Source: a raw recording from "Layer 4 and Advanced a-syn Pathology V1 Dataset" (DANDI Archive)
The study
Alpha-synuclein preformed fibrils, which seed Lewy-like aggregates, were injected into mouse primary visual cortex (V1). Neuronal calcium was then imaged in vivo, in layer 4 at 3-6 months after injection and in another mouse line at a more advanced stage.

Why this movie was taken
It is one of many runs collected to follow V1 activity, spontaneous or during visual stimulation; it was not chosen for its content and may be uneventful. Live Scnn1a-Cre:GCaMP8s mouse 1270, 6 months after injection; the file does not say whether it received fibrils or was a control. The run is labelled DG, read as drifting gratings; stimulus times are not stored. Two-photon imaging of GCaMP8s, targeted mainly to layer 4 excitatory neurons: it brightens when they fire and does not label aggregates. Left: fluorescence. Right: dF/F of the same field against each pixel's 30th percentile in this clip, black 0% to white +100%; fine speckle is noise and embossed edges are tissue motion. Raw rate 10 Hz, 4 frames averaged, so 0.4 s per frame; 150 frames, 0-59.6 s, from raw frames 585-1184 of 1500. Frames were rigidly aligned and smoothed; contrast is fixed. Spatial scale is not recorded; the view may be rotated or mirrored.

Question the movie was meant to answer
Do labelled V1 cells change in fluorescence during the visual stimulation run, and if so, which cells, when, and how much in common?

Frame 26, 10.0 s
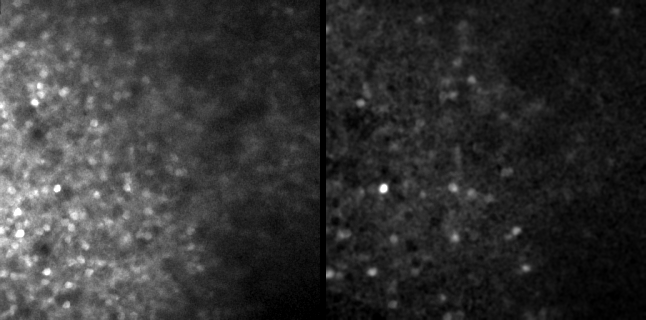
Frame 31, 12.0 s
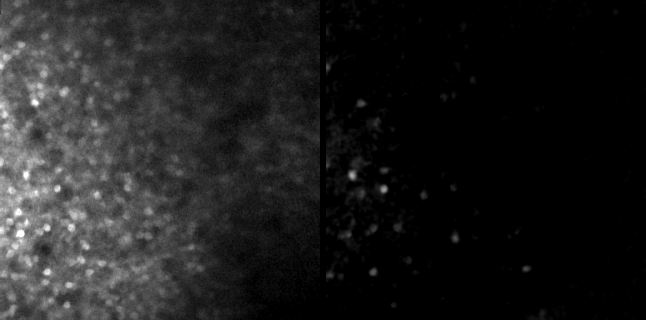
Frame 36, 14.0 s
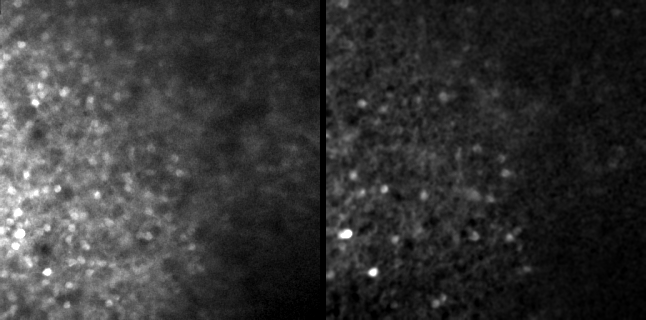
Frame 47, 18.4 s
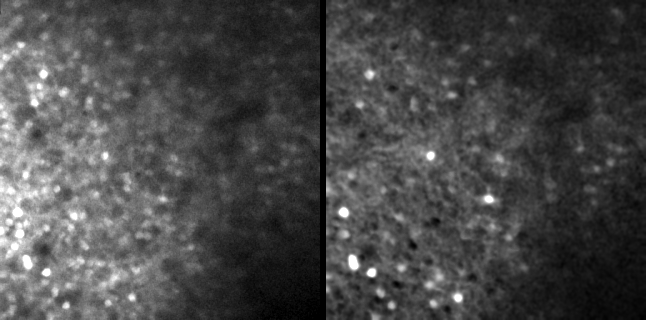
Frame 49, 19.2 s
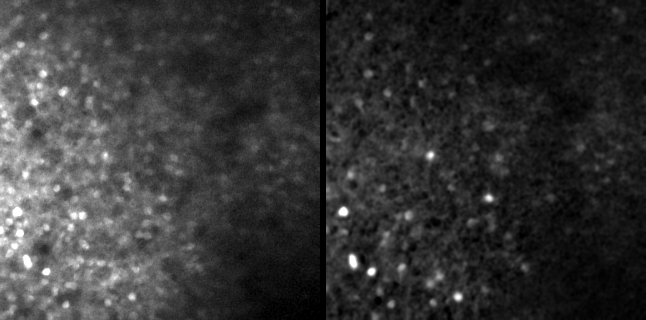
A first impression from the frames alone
Neurons are engaged for tens of seconds and then silent, as if the available pool changes at about 32-40 s. Seen: one lower dense-flank neuron stands above baseline in nearly every displayed frame from 10.0 to 32.4 s, through several shared rises and quiet gaps, and is barely seen afterwards. A lower mid-field neuron shows the reverse: absent early, faint at 41.6 s, then active around 42.4, 46.8, 49.2, 52.4, 57.6 and 59.6 s. Inference: this is slower than any single grating cycle and could reflect a slow excitability or arousal state, stimulus blocks, or a slow focus change that swaps the imaged cells.

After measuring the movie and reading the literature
Some visual neurons stay active for tens of seconds
One visual cortex neuron stayed active for about 25 seconds and then went quiet while another became active later; about one cell in eight in this recording had a bout of at least 15 seconds, and similar bouts occur in five other recordings, two of them without a stimulus, but the cause is untested.

First, what cannot be tested: stimulus times, pupil and running are absent, injection status is unknown, and only 60 of 150 s were available. Cause is therefore inference throughout.

The two cells behave nearly as described. E brightens at about 9 s and stays high, with dips, to about 33 s, then remains at rest. L1 rises from about 38 s and peaks at 42.4 s; it was weakly active at 2-3 s, so "absent early" is too strong. Their correlation of -0.70 is uninformative, since they were picked for being opposite.

The proposed refutation fails. Both somata persist in all blocks, and E's contrast over its ring is 435 before and 415 after its bout. Surrounding quiet structure with E on matches that with E off at 0.98-0.99 before 20 s, like a shift of half to three-quarters of a pixel at most. At 24-32 s it falls to 0.968, which realignment barely restores, so a small focus change there remains possible.

Long bouts are more than chance bunching of 4 s events: 13 of 105 ROIs have bouts of 15 s or more against 2.1 after shuffling. All 5 other movies show an excess, 104 of 538 ROIs, including 29 of 149 and 7 of 53 in two spontaneous runs. But this bridges gaps up to 2.4 s; without bridging main has 1 of 105, and the five others 1, 7, 3, 1 and 1. Long engagement is a minority behaviour: the median bout is 8.4 s.

The wider claim, that the pool changes at 32-40 s, is weak. Change exceeds shuffled data at 35.2 s but also at 20.4 s, and simultaneous step-offs are 17 against 16. Only 3 of 5 other movies show a change above null.

Processing could not easily make the result: rigid alignment, 0.4 s averaging and smoothing act on shorter scales, E and L1 show it in the fluorescence panel, and clipping only flattens peaks. The 60 s excerpt and per-clip 30th-percentile baseline do limit it: a one-minute clip can make a slow fluctuation look like a lasting state change, and cuts bouts at its ends.

I favour ordinary slow modulation (65%) over stimulus blocks (25%) because spontaneous runs have such bouts; that shows gratings are not required, not that they were irrelevant here. Infraslow, partly opposed single-cell rate changes are known in mouse cortex (PMC6458908). No source paper was found. What remains is an example, not a finding.

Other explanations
1. Multi-cycle stimulus blocks: about 25% for this movie. For: 4 s rhythm; abrupt changes in other2 (about 22 s; 25 simultaneous step-offs, null 15) and other3 (36-41 s; 38, null 29). Against: excess long bouts in both spontaneous runs, and no regular block length found. The spontaneous runs show that long bouts can occur without gratings; they do not show that gratings did not cause E's or L1's. Test needed: stimulus identity and time.
2. Focus or z drift: about 7%. For: the 24-32 s structural dip above, and three other cells (34,45), (105,88) and (224,100) that brighten around 20-33 s. Against for E: it was already on at 9-20 s when structure was 0.977-0.989 of the start, and the soma survives afterwards. z was not measured, and the soma test has limited sensitivity.
3. Display or indicator artefact: about 2%. Clipping flattens E's top, not its edges; bleaching is small (E 1359 to 1239). The median ROI half-width of 4 s makes indicator decay alone unlikely to hold 24 s.
4. Fibril-related hyperactivity: about 1%; injection status unknown, not testable.

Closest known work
Nearest opened: PMC6458908 (Okun et al. 2019; passages read). Infraslow single-neuron rate changes in mouse medial prefrontal cortex; Fano factors in 16 s bins 4.8 times shuffled trains; at or below 0.3 Hz at least 28% of cells out of phase with the population; infraslow rate tracks pupil. Same: slow, partly opposed modulation of single cells. Differs: region, electrophysiology, multi-hour recording, arousal measured. Left as new: only another example, in layer 4-targeted V1 calcium imaging.
PMC8643497 (opened, passages read): awake alpha-synuclein seeding imaging in S1; slow fluctuations are removed by a sliding percentile, so the passages read do not address this.
PMC5955878 (opened, passages read): V1 two-photon in absence seizures; cell participation varies over minutes to days; different phenomenon.
PMC5766587 and PMC9481246: search openings only; slow firing ensembles in isolated somatosensory cortex, and behavioural state contributing to response drift.

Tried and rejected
Focus change as the main cause of E's bout, though not excluded for a part at 24-32 s. Clipping and bleaching as causes of the on/off times. A unique pool switch at 32-40 s: equal-sized change at 20.4 s, step-offs 17 against null 16. A 34 s split gives mean preference 0.646 against null 0.58, p about 0.01, a small excess; other4 and other2 show none. Regular stimulus blocks searched for, not established. Bout length by the strictest rule (half of the maximum, no bridging) gave 20 s or more in 1, 0, 0, 1, 1, 0 ROIs for main, other6, other4, other2, other3, other5, so counts depend strongly on the rule. Restricted to strong ROIs (dF/F 0.4 or more), bridged bouts of 15 s or more remain in main (5 of 52), other2 (12 of 47), other3 (28 of 158), other4 (20 of 108), other5 (2 of 21), but not other6 (0 of 5). A check failed on syntax and was rerun as a check.

